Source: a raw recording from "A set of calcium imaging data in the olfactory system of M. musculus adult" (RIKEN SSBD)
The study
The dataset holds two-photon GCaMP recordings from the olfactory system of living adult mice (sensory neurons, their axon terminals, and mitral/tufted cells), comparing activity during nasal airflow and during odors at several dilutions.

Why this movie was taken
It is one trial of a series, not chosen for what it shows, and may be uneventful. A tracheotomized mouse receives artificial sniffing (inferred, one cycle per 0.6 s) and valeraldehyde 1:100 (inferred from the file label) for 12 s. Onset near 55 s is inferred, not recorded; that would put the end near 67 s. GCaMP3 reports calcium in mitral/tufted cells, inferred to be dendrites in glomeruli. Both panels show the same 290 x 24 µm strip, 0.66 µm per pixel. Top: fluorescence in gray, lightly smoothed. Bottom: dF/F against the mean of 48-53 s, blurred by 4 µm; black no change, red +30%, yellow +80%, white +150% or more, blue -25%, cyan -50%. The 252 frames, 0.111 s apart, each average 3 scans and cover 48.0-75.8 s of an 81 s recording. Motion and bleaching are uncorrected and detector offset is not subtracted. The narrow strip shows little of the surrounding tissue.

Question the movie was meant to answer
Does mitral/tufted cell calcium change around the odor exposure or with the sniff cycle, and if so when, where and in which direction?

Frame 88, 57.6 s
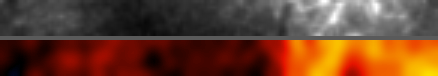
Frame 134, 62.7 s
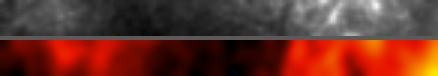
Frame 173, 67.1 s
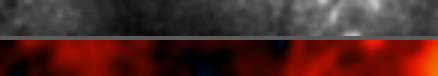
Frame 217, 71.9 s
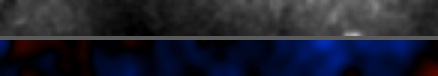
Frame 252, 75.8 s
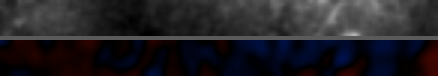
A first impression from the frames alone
After odor the airflow rhythm is depressed mainly in one glomerulus and regrows while its level partly recovers. Measured in the notes: the swing in the brighter stretch falls from 7-8% before odor to about 1.4% afterward and regrows to about 3%, while its mean deficit eases from about 7% to 5%. The dimmer swing changes much less and regains its former size. Inference: valeraldehyde and airflow may share one sensory pathway in the brighter glomerulus, so adaptation to odor also blunts the airflow response. Established: sensory neurons can respond to both odor and mechanical airflow. Bleaching would not readily shrink a fractional swing fivefold and then restore it. Saturation, lingering inhibition and altered focus remain possible.

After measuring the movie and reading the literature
Odor briefly silences airflow rhythm, sparing one patch
After 12 seconds of odor, the small calcium pulse that each puff of clean air normally causes almost vanishes for about two seconds in the brightest patch of one imaged strip of mouse olfactory bulb and regrows to about half size by the end of the clip, in all four trials, while a nearby patch that also responded to the odor keeps most of its pulse.

The cause of this effect is untested: only mitral/tufted cells in one field were imaged, with no blank-odor trials, sensory-terminal movies or drugs. What follows separates what is seen from what is inferred.

Mitral and tufted cells follow each sniff even in clean air. In the brightest neuropil that swing is 7.8% before odor in this movie. It falls to 0.9% in the two seconds after odor, then regrows to 2.5 and 3.3%, while the mean deficit eases from about 7 to 5%. All 4 of 4 trials agree: 0-13% of the swing is retained at first and 42-55% at the end. The first value is about noise. Saturation, drift and frame averaging do not explain it.

The first reader's 'mainly in one glomerulus' needs changing. The dim middle also loses about two thirds of its swing, and the far-right edge probably loses most of its swing with its level still raised, though it is noisy and trial 29 disagrees. The left stretch stands out by keeping 42-103%, and 90-132% by the end. It is weakened too in 3 of 4 trials, so it is relatively spared, not untouched. Its rhythm shows that airflow continued.

Inside the bright stretch, places with a larger fractional airflow swing have a larger fractional deficit (r 0.84; 0.81-0.82 across separate trials). Odor response size does not predict it (r 0.04). The lowered level and lost rhythm are thus probably one event, the loss of airflow-driven activity. This fits suppression at the nose or in the bulb. The missing link to odor response counts somewhat against simple adaptation driven by odor strength.

The left also differs in timing: airflow and odor peaks lie about 111 degrees apart, against 9-39 elsewhere. Yet phase difference does not predict sparing in a graded way; outside the left the trend reverses. With one spared stretch, this is a lead only.

I favour adaptation of an input shared by odor and airflow (about 45%), with glomerulus-specific bulb inhibition close behind (about 32%). The nearest work I opened finds habituation of mitral/tufted glomerular responses after a 30 s odor, traced to the periphery and extending to similar odors (PMC4585128). Another finds adaptation added in the bulb (PMC8474650). What remains new is the test stimulus, clean airflow, and the relative sparing of one neighbour.

The probable source, Iwata et al. 2017, could not be read, and one of its figures may plot this trial. Recovery is unfinished at the clip's end. I rate this a repeatable new case of odor habituation, in one field.

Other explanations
1. Lingering bulb inhibition, about 32%. For: level below baseline, recovery in seconds, a brief dip in the left, deficit unrelated to odor response size (r 0.04). Against: the left dips yet keeps 42-103% of its swing; the right edge is probably reduced with its level raised. Glomerulus-specific inhibition fits everything seen.

2. M/T after-hyperpolarization or sensory-synapse depletion, about 12%. For: activity-dependent and seconds long. Against: the left is relatively spared despite a comparable relative odor response, and deficit does not follow odor response within bright.

3. Indicator effect (GCaMP3 insensitive at low calcium, or slow odor tail), about 5%. For: the swing is lost where the level is lowest in bright. Against: the left dips and keeps its swing. A slow tail may contribute at the right edge.

4. Artefact (axial motion, focus, airflow waveform changed at valve closure), about 6%. Against: 4/4 repeat, regrowth, small shifts, left rhythm kept. Axial motion cannot be tested in a single plane. A waveform change that spares the left is not excluded without blanks.

Projection, averaging or excerpting: averaging 3 scans scales a 0.6 s rhythm by 0.94 before and after alike, so it cannot create the loss. The sniff peak stays near 1.65 Hz after odor, so aliasing or a rate change is not the cause. The narrow strip cuts the right-edge area short and the excerpt ends before recovery; both limit claims but do not create the bright-stretch loss.

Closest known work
Nearest: PMC4585128 (opened). GCaMP2 in mouse M/T and excitatory juxtaglomerular cells; a 30 s odor cuts later responses to about 70% at 1 min, recovering by 6 min, with cross-habituation to similar odors and unchanged olfactory nerve responses, so peripheral. Same: odor history weakens later glomerular responses. Differs: it tests later odors, not the airflow rhythm; here the loss is deeper and regrows in seconds. Left as new: the test stimulus is clean airflow, and one nearby stretch is relatively spared.

PMC8474650 (opened): M/T output adapts to repeated odor while receptor input is comparatively stable, favouring a bulb site.
PMC7378796 (opened): sniff-locked calcium in terminals, mitral and tufted cells; no post-odor loss in the passages read.
PMC3027679 (opened): deodorized airflow alone synchronizes rat M/T firing; no odor after-effect in the passages read.
PMC13116878 (opened): cites Iwata 2017 for airflow responses in about 50% of sensory-axon glomeruli but 80% of mitral-dendrite glomeruli; compatible with some M/T airflow rhythms arriving by another route.
PMC12506969 (opened): airflow discrimination behaviour; no odor adaptation of the rhythm in the passages read.

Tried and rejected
- Airflow stopping everywhere after odor: rejected, the left rhythm continues.
- Sideways motion making the left rhythm: not supported. Its 2.7 Hz component making it: rejected by the joint fit.
- Fit-frequency error behind the bright phase shift: rejected, left phase returns to about 0.
- Brightness alone behind the deficit-swing match: rejected (partial r 0.78, fractional 0.84); the raw 0.94 was inflated.
- Phase difference as a graded predictor: not supported.
- Residual odor response cancelling airflow in bright: not favoured since the swing grows steadily; not modelled.
- Ten searches found no report of odor suppressing the clean-air rhythm.

